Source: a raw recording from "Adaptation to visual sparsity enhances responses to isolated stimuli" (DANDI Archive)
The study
The authors image genetically targeted neurons of the motion-vision pathways in living, head-fixed Drosophila viewing light and dark patterns. They ask how ON (brightening) and OFF (darkening) pathway neurons adapt to stimulus sparsity, that is, whether contrast changes are rare and isolated or dense.

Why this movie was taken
It is one of many recordings covering several cell types. Here Mi1 neurons (ON-pathway medulla cells) of a 2-7-day-old female express GCaMP6f (brighter = more calcium; genotype listed as +;UASGC6f;R19F01; 930 nm excitation). One optic-lobe plane is shown. Top: fluorescence. Bottom: difference from each pixel's median in this clip (grey none, white brighter, black dimmer). The clip is one minute from 2.9 min into a 7 min recording: 195 frames, each averaging 4 raw frames, about 0.31 s apart at the stated 13 frames/s (a conflicting rate of 3 is also in the file). Background was subtracted per frame, the image smoothed, contrast fixed. Stimulus identity and timing are not recorded; no scale. Speckle is photon noise; paired black and white edges may be tissue motion; faint stripes may be stray stimulus light. Bleaching was not corrected. Orientation may be rotated or mirrored.

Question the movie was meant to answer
Does calcium in Mi1 neurons change during visual stimulation, and where, when and in which direction?

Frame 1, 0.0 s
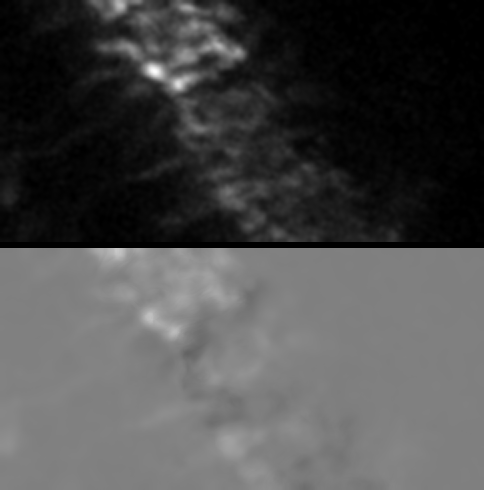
The band of tangled processes is a sheet of Mi1 arbors in the medulla, with faint neurites leaving along one side, probably toward another layer or the cell bodies; the layer itself can't be identified from this plane. From other work, each retinotopic column holds one Mi1 cell. Light depolarises photoreceptors, their histamine hyperpolarises L1, and L1 releases less glutamate. Inhibition of Mi1 then eases. The chloride channels GluClα (glutamate-gated) and Rdl (GABA-gated) both contribute to this ON response, and removing GluClα from the target cell alone does not abolish it [PMC6845231]. Mi1 therefore depolarises to brightening, calcium enters, and the cell excites T4 motion detectors with acetylcholine. GCaMP6f reports that calcium, lagging voltage by fractions of a second. The experiment probes how this ON response depends on whether contrast changes are rare or dense.

At this moment one group of neighbouring arbors is much brighter than the rest of the band, with its strongest varicosities at an abrupt border with dim neighbours. Brightness alone could reflect expression or focus, but this group also lies above its own median for the minute, which fits raised calcium in a set of adjoining columns, possibly those viewing a brightened patch. Dark margins beside it suggest some tissue displacement, and uncorrected bleaching could also lift early frames. The dim arbors are mixed and close to their medians. Only later frames can separate a response from these alternatives.

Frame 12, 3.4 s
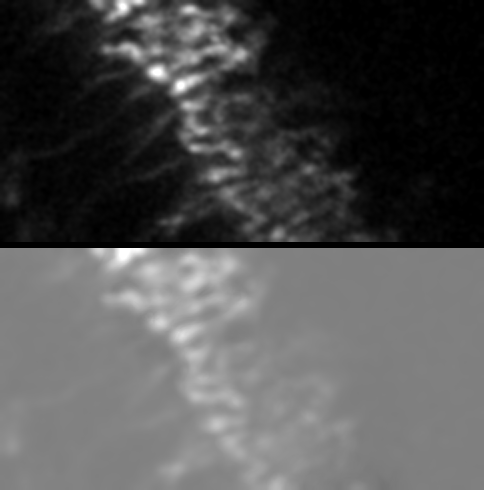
Calcium in these Mi1 arbors seems to change in patches, but the medulla also moves, so the first reversals are mixed. At 0.6 s the bright group stays above its median while the middle arbors fall to about 0.7 of theirs. The tissue is shifting by then, and at 0.9 s it is displaced furthest and the far arbors look redrawn. By 1.2 s the middle arbors have more than doubled, to about 1.5 times their median, while the bright group's strongest varicosities drop to about 0.6 and their layout is still disturbed. By 1.8 s those varicosities are back and most of the band is raised. Near 3.1 s the far arbors, especially their outer part, dip while the middle ones stay high, and by 3.4 s nearly all are above median again.

Such fast, reversible changes rule out bleaching as the main cause. The middle arbors regain their usual layout as they brighten and end higher than before the displacement, which fits a real calcium rise, probably brightening that eases the inhibition controlled by L1. The varicosities' dip is weaker evidence, because it coincides with movement. Without stimulus timing, the link to light is inferred.

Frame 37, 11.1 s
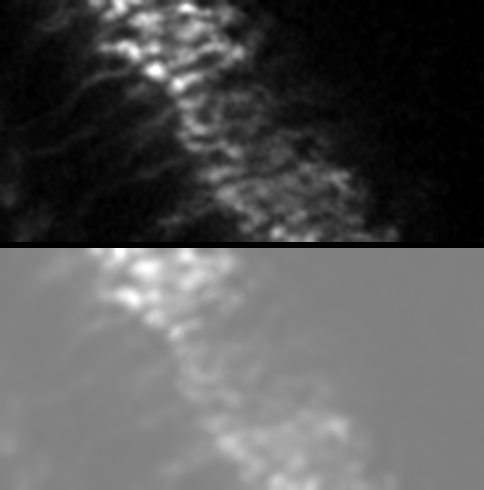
Calcium in the Mi1 band keeps changing column group by column group, with the far arbors changing most. The brightest arbors stay well above their median through these nearly 8 s, with only brief dips. The outer far arbors climb from about their median at 4.6 s to nearly twice it by 5.2-6.2 s, collapse below it at 6.8-7.1 s, recover by 8.3 s and are high again at 10.8-11.1 s. At 6.8 s the middle arbors are rising as the far ones fall. The middle arbors have their own short dips near 6.2, 9.5 and 10 s and recover within about half a second.

Opposed changes within the same plane fit separate retinotopic inputs, probably local brightening and darkening relayed through L1, better than a global gain change. The bright and middle arbors keep their layout closely, and GCaMP6f could follow rises and falls of this speed. Small sideways shifts do accompany some far-arbor dips, including the one at 6.8 s, so part of that swing may come from movement.

The bright group's plateau is harder to read. GCaMP6f decays well within this time, so sustained calcium would need continuing or repeated input. But a level always above the median may only mean that this group is dimmer later, through bleaching or drift.

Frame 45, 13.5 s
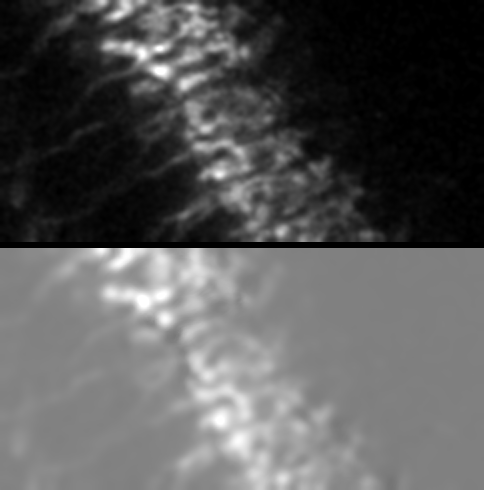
Mi1 signal steps up across nearly the whole band around 12 s, but the tissue settles at a slightly different focus at the same time. The middle arbors, especially the side facing the neurites, gain by about half between 11.4 and 12.6 s and stay high to 13.5 s. The inner far arbors and the neurites rise with them. Only the outer part of the far arbors fades at first, from 11.1 to 11.7 s, before regaining much of its level by 12.6 s. Brightening over many columns could do this by easing the inhibition that L1 controls.

However, the anatomy changes too: several neurites sharpen together, the rounded middle arbor is redrawn, the far arbors' border changes, and varicosities in the bright group brighten and fade side by side. The new layout appears within about a second and then holds. Calcium alone would not redraw processes this way, so a modest axial shift probably contributes. One plane cannot say how much of the step is calcium.

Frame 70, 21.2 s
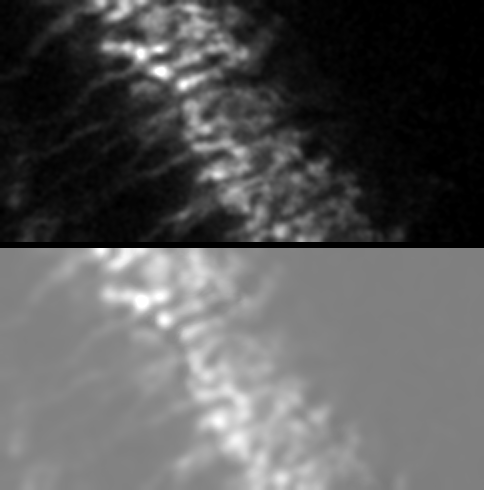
Calcium in the outer far Mi1 arbors rises and falls repeatedly while the rest of the band holds steady. These arbors peak near 15.1, 17.5 and 19.4 s and sink near 14.5, 16.6, 18.6 and 20.9 s, swinging by about a quarter around their mean roughly every 2 s. Their branches stay in place between peak and trough, and the swings do not follow the small sideways shifts. The bright group and the middle arbors change by only a few per cent meanwhile. GCaMP6f can follow a rhythm this slow, and a cause confined to one set of columns fits local input, probably repeated brightening and darkening relayed through L1. The stimulus is unknown, so this remains an inference.

The rest of the band, neurites included, stays on a plateau above its median. From other work, Mi1 answers a light step with a transient and then a sustained lower level [PMC6845231], so steady calcium is possible. But the excess largely copies the anatomy, and a dimmer or differently focused state elsewhere in the minute would also produce it. The plateau is therefore not yet evidence of an ON response.

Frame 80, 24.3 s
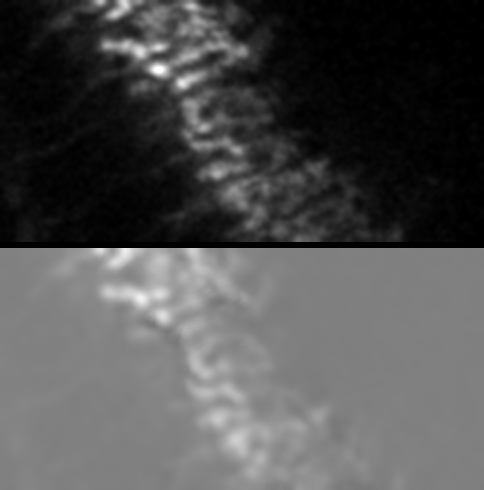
Mi1 fluorescence drops abruptly after holding its plateau to 23.7 s, and falling calcium is the better reading. The fall begins by 24.0 s, and at 24.3 s the middle arbors, far arbors and neurites have each lost about 30%. The bright group has lost about 18%, though its strongest varicosities saturated the display beforehand, so their loss is understated. Bleaching would not act this fast.

A focus change also fits poorly, because the arbors keep the layout they had on the plateau, apart from a very small sideways shift that explains the dark edge beside the bright varicosities. If these columns were darkened, L1 would release more glutamate, inhibition would hold Mi1 down, and GCaMP6f could report the fall within about 0.6 s. Neurites belonging to the same cells could lose calcium too, so their fading does not by itself mean defocus. That arbors and neurites fall together suggests a change shared by most of the visible columns, such as a step to darkness or a modulatory state. A sudden loss of excitation or collected light could look similar, and the stimulus is not recorded.

Earlier in this stretch the arbors held their plateau, with the far arbors still fluctuating most.

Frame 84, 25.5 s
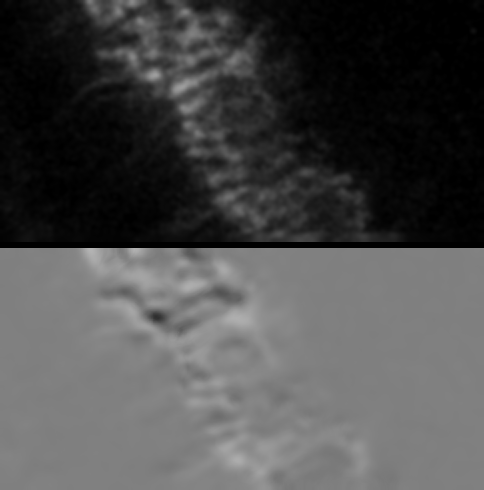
The Mi1 arbors finish a rapid fall in probable calcium, and then the medulla jolts at 25.5 s. From 24.3 to 24.9 s the whole band keeps dimming and then levels off at about 0.6 of its plateau: bright group, middle arbors, far arbors and neurites all lose similar fractions within about a second of the first drop. Branches stay in place through 25.2 s, with only slightly softer outlines. A focus drift should have redrawn them, so falling calcium as visual drive or excitability wanes fits better, at a pace plausible for GCaMP6f.

Within the next frame the band is displaced. The familiar layout is still largely recognisable but lies to one side and looks softer, and a curved neurite stands out beside it. Dark traces of the old branches therefore sit next to bright ones. Calcium changes within fixed arbors could not do this; probably the fly moved or a muscle in the head tugged the brain. The dark marks at 25.5 s cannot be read as Mi1 cells being inhibited.

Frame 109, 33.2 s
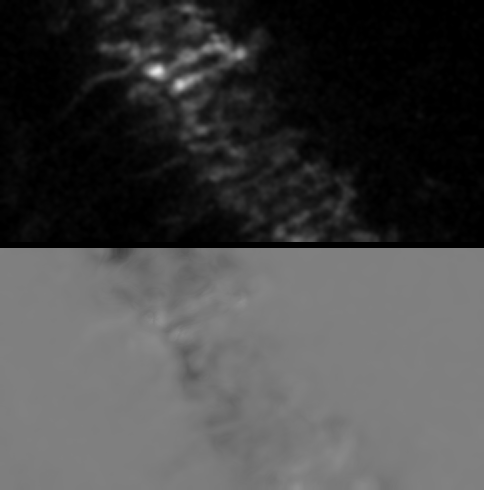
The medulla settles, jolts a second time, and then the Mi1 arbors dim steadily in a way that fits falling calcium. After smearing at 25.8 s the familiar branches are back by 26.2 s. From 26.5 to 27.7 s they keep the layout of the first ten seconds at about 0.8 of that earlier brightness. The band blurs and shifts again from 28.0 to 28.6 s, leaving dark traces beside bright branches, and is back in place by 28.9 s. Both displacements were therefore reversible, and the excess between them is a partly fallen level rather than an ON response.

From 28.9 to 33.2 s the middle and far arbors lose close to half their signal, and those beyond the bright group sink well below their medians. They keep their pattern. The bright varicosities and the curved neurite hold their level over this time, so the loss is uneven along the band. Local darkening, with L1 releasing more glutamate onto its targets, could do this. The fall is much slower than GCaMP6f's own decay, so the drive or excitability would have to wane over seconds. A small tilt or depth change remains possible, and the stimulus is unknown.

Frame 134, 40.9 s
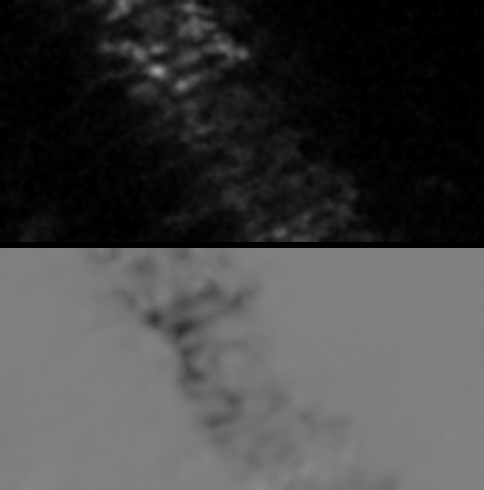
The Mi1 arbors sink into a low state that is best explained by lower calcium, with one tissue movement on the way. The bright group joins the decline at 34.2-34.5 s as neurites fade. At 35.4-35.7 s the band smears and its varicosities vanish, too complete a loss of structure for calcium alone, but by 36.3 s the branches are back.

From 36.6 to 40 s the band stands at about a quarter of its 13-23.7 s plateau in the bright group and less than a fifth in the middle and far arbors, yet its layout is close to the plateau's. Faint structures beyond the arbors keep about four-fifths of their brightness, so a loss of excitation or collected light cannot explain this. Nor does bleaching, since the band rose before it fell. A depth change should have redrawn the branches; it may add to the unevenness. Probably these columns receive less light or the circuit is less excitable.

Brief local recoveries stand out from this floor. The bright varicosities nearly double from 38.5 to 39.1 s with their layout kept, the outer far arbors more than double from 39.4 to 40.6 s, and the arbors beyond the varicosities brighten from 40.0 to 40.6 s. These separate timings fit brief ON responses in different columns, although unproven.

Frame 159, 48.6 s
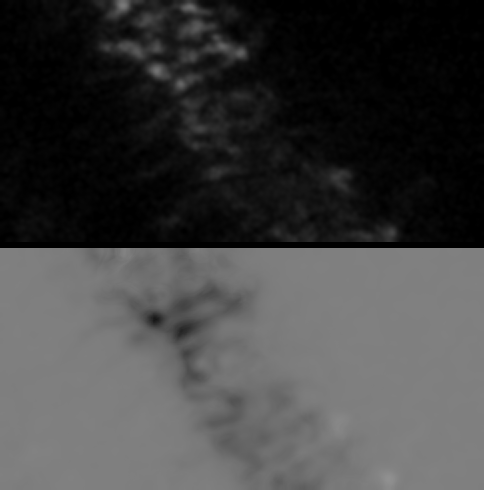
The Mi1 arbors stay in their low state, with short local gains and then another jolt of the medulla. The two main varicosities lose their partial recovery by 42.2 s. The outer far arbors brighten at 42.5 s, with their rim above median, fall back by 43.1 s, and brighten again at 44.0 s, each time within two or three frames and with their branches kept. GCaMP6f could report brief ON responses of this kind as local brightening eases the inhibition controlled by L1.

From 43.7 to 44.9 s the arbors beyond the main varicosities about double, parts of them rising above median, while those varicosities and the middle arbors stay low. Calcium in just these columns is possible, but a curved neurite came into view beside them at 43.4 s and their layout fits less well at 44.9 s, so a tilting plane is at least as likely.

The band smears at 45.5 s, and at 45.8-46.5 s other processes replace the familiar varicosities. The old layout is back by 47.4 s, so this step is reversible movement to another depth. Afterwards the inner far arbors are weaker, while two patches at their outer edge stand out, so the tissue may not have settled at quite the same depth.

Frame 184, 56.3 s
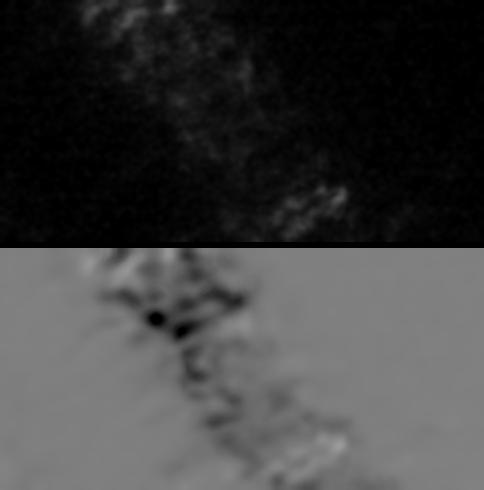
The Mi1 arbors stay dim, and two jolts of the medulla frame a few brief gains. The outer far arbors strengthen at 50.2 s and fade by 51.4 s. The bright group, low at 49.5-49.8 s, then doubles between 52.0 and 52.3 s while the middle and far arbors barely change. Its branches stay in place, so a local ON response relayed through L1 could explain it, but the frame before was softer and neurites also become clearer at 52.3 s, so refocusing may contribute.

From 52.9 s the band shifts and blurs, and by 53.2-53.5 s its layout has gone entirely. The old branches return displaced at 53.8 s and settle by about 54.5 s. The two outer far patches reappear, and the bright group looks dimmest, in this same movement, so their opposite changes at 53.8 s are not evidence of opposed calcium. Muscle pulling on the brain is a possible cause.

By 56.0-56.3 s a second displacement removes the main varicosities and neurites, diffuse processes occupy the middle, and a comb of fine branches appears among the far arbors. The deep negative signal marks the vacated branches and cannot be read as Mi1 inhibition, nor the new branches as an ON response.

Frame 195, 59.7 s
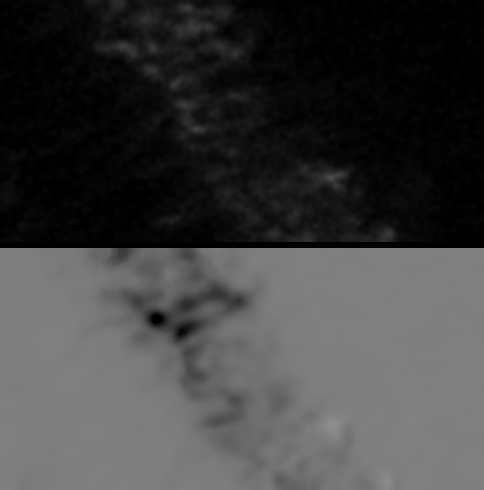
The medulla returns from the jolt, and the minute ends with the Mi1 arbors in much their old layout but far dimmer. The band is smeared at 56.6 s, back but displaced at 56.9 s, and settled by 57.5 s. The two main varicosities are recognisable again in the bright group, at about a fifth of their median. Bright group, middle arbors and neurites stand at about a fifth of their level in the first ten seconds, and the far arbors at about a third. Most of the layout matches that earlier one, least well in the far arbors. Lower calcium therefore probably explains most of the loss, with a small depth change and bleaching as possible additions.

At 59.1 s the rounded middle arbor and its close neighbours nearly double, though still below median, and fall back by 59.7 s. A few nearby neurites brighten with them, while the bright group gains far less. GCaMP6f could follow a brief ON response of this kind, shared by arbors and their own neurites; a momentary local focus shift is the alternative. One outer far patch stays above median from 58.5 s, which is ambiguous.

Without stimulus timing, none of these changes can be tied to light.

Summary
Each medulla column holds one Mi1 cell. From other work, brightening inhibits L1 through photoreceptor histamine, L1 releases less glutamate, and Mi1 is freed from inhibition that involves both GluClα and Rdl [PMC6845231]. Calcium then enters, and Mi1 excites T4.

Here, groups of Mi1 arbors changed separately during the first 11 s, the outer far arbors most. Around 12 s nearly the whole band stepped up as the focus changed slightly. It then held a plateau to 23.7 s, while only the outer far arbors kept rising and falling about every 2 s. Between 24.0 and 24.9 s the band fell to about 0.6 of the plateau. After jolts at 25.5-25.8 and 28.0-28.6 s it declined again. By 36.6-40 s it stood at about a quarter of the plateau or less. It stayed low to the end, with brief local gains. Further movements came at about 35.5, 46, 53 and 56 s.

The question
Yes, probably, but no change can be tied to light. The strongest calcium signal is a decrease across the band, from 24.0 to about 36 s. Arbors and neurites fell several-fold, yet their layout stayed close to the plateau's, which argues against drift. The signal had risen before it fell, which argues against bleaching, and faint structures beyond the arbors kept about four-fifths of their brightness, which argues against lost excitation. Increases were local: the outer far arbors swung by about a quarter in place from 13.5 to 21 s, and small groups brightened near 39, 40.5, 42.5, 44 and 59.1 s. The reversals at 0.6-1.2 s are weaker, because the tissue moved at 0.9 s. Changes during the jolts are movement. In two other Mi1 recordings of this dataset most of the field brightens about twofold or more in pulses of roughly a second; no regular pulses of that kind are clear here.

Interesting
1. Mi1 signal fell in two phases, one within a second and one over about eight seconds. The first could be a step to darkness. The second is slower than GCaMP6f, so waning light, adaptation or a change in behavioural state may be involved. I am fairly confident of lower calcium, not of the cause. Known light steps with a calcium-insensitive red marker would test it.

2. The outer far columns fluctuated about every 2 s while their neighbours were steady. Local visual input is the simplest explanation, with moderate confidence; movement seen only at that edge is the alternative. Small spots flashed at known times there would separate these.

3. The medulla jolted repeatedly and returned. At 25.5 s the arbors mainly shifted sideways, but at 46, 53 and 56 s other processes entered the plane. Muscle contraction in the head, retinal muscles included, could pull on the brain. I am fairly sure of the movement, but its source is a guess. Filming the proboscis and legs, or immobilising the muscles, while imaging a structural marker would test it.

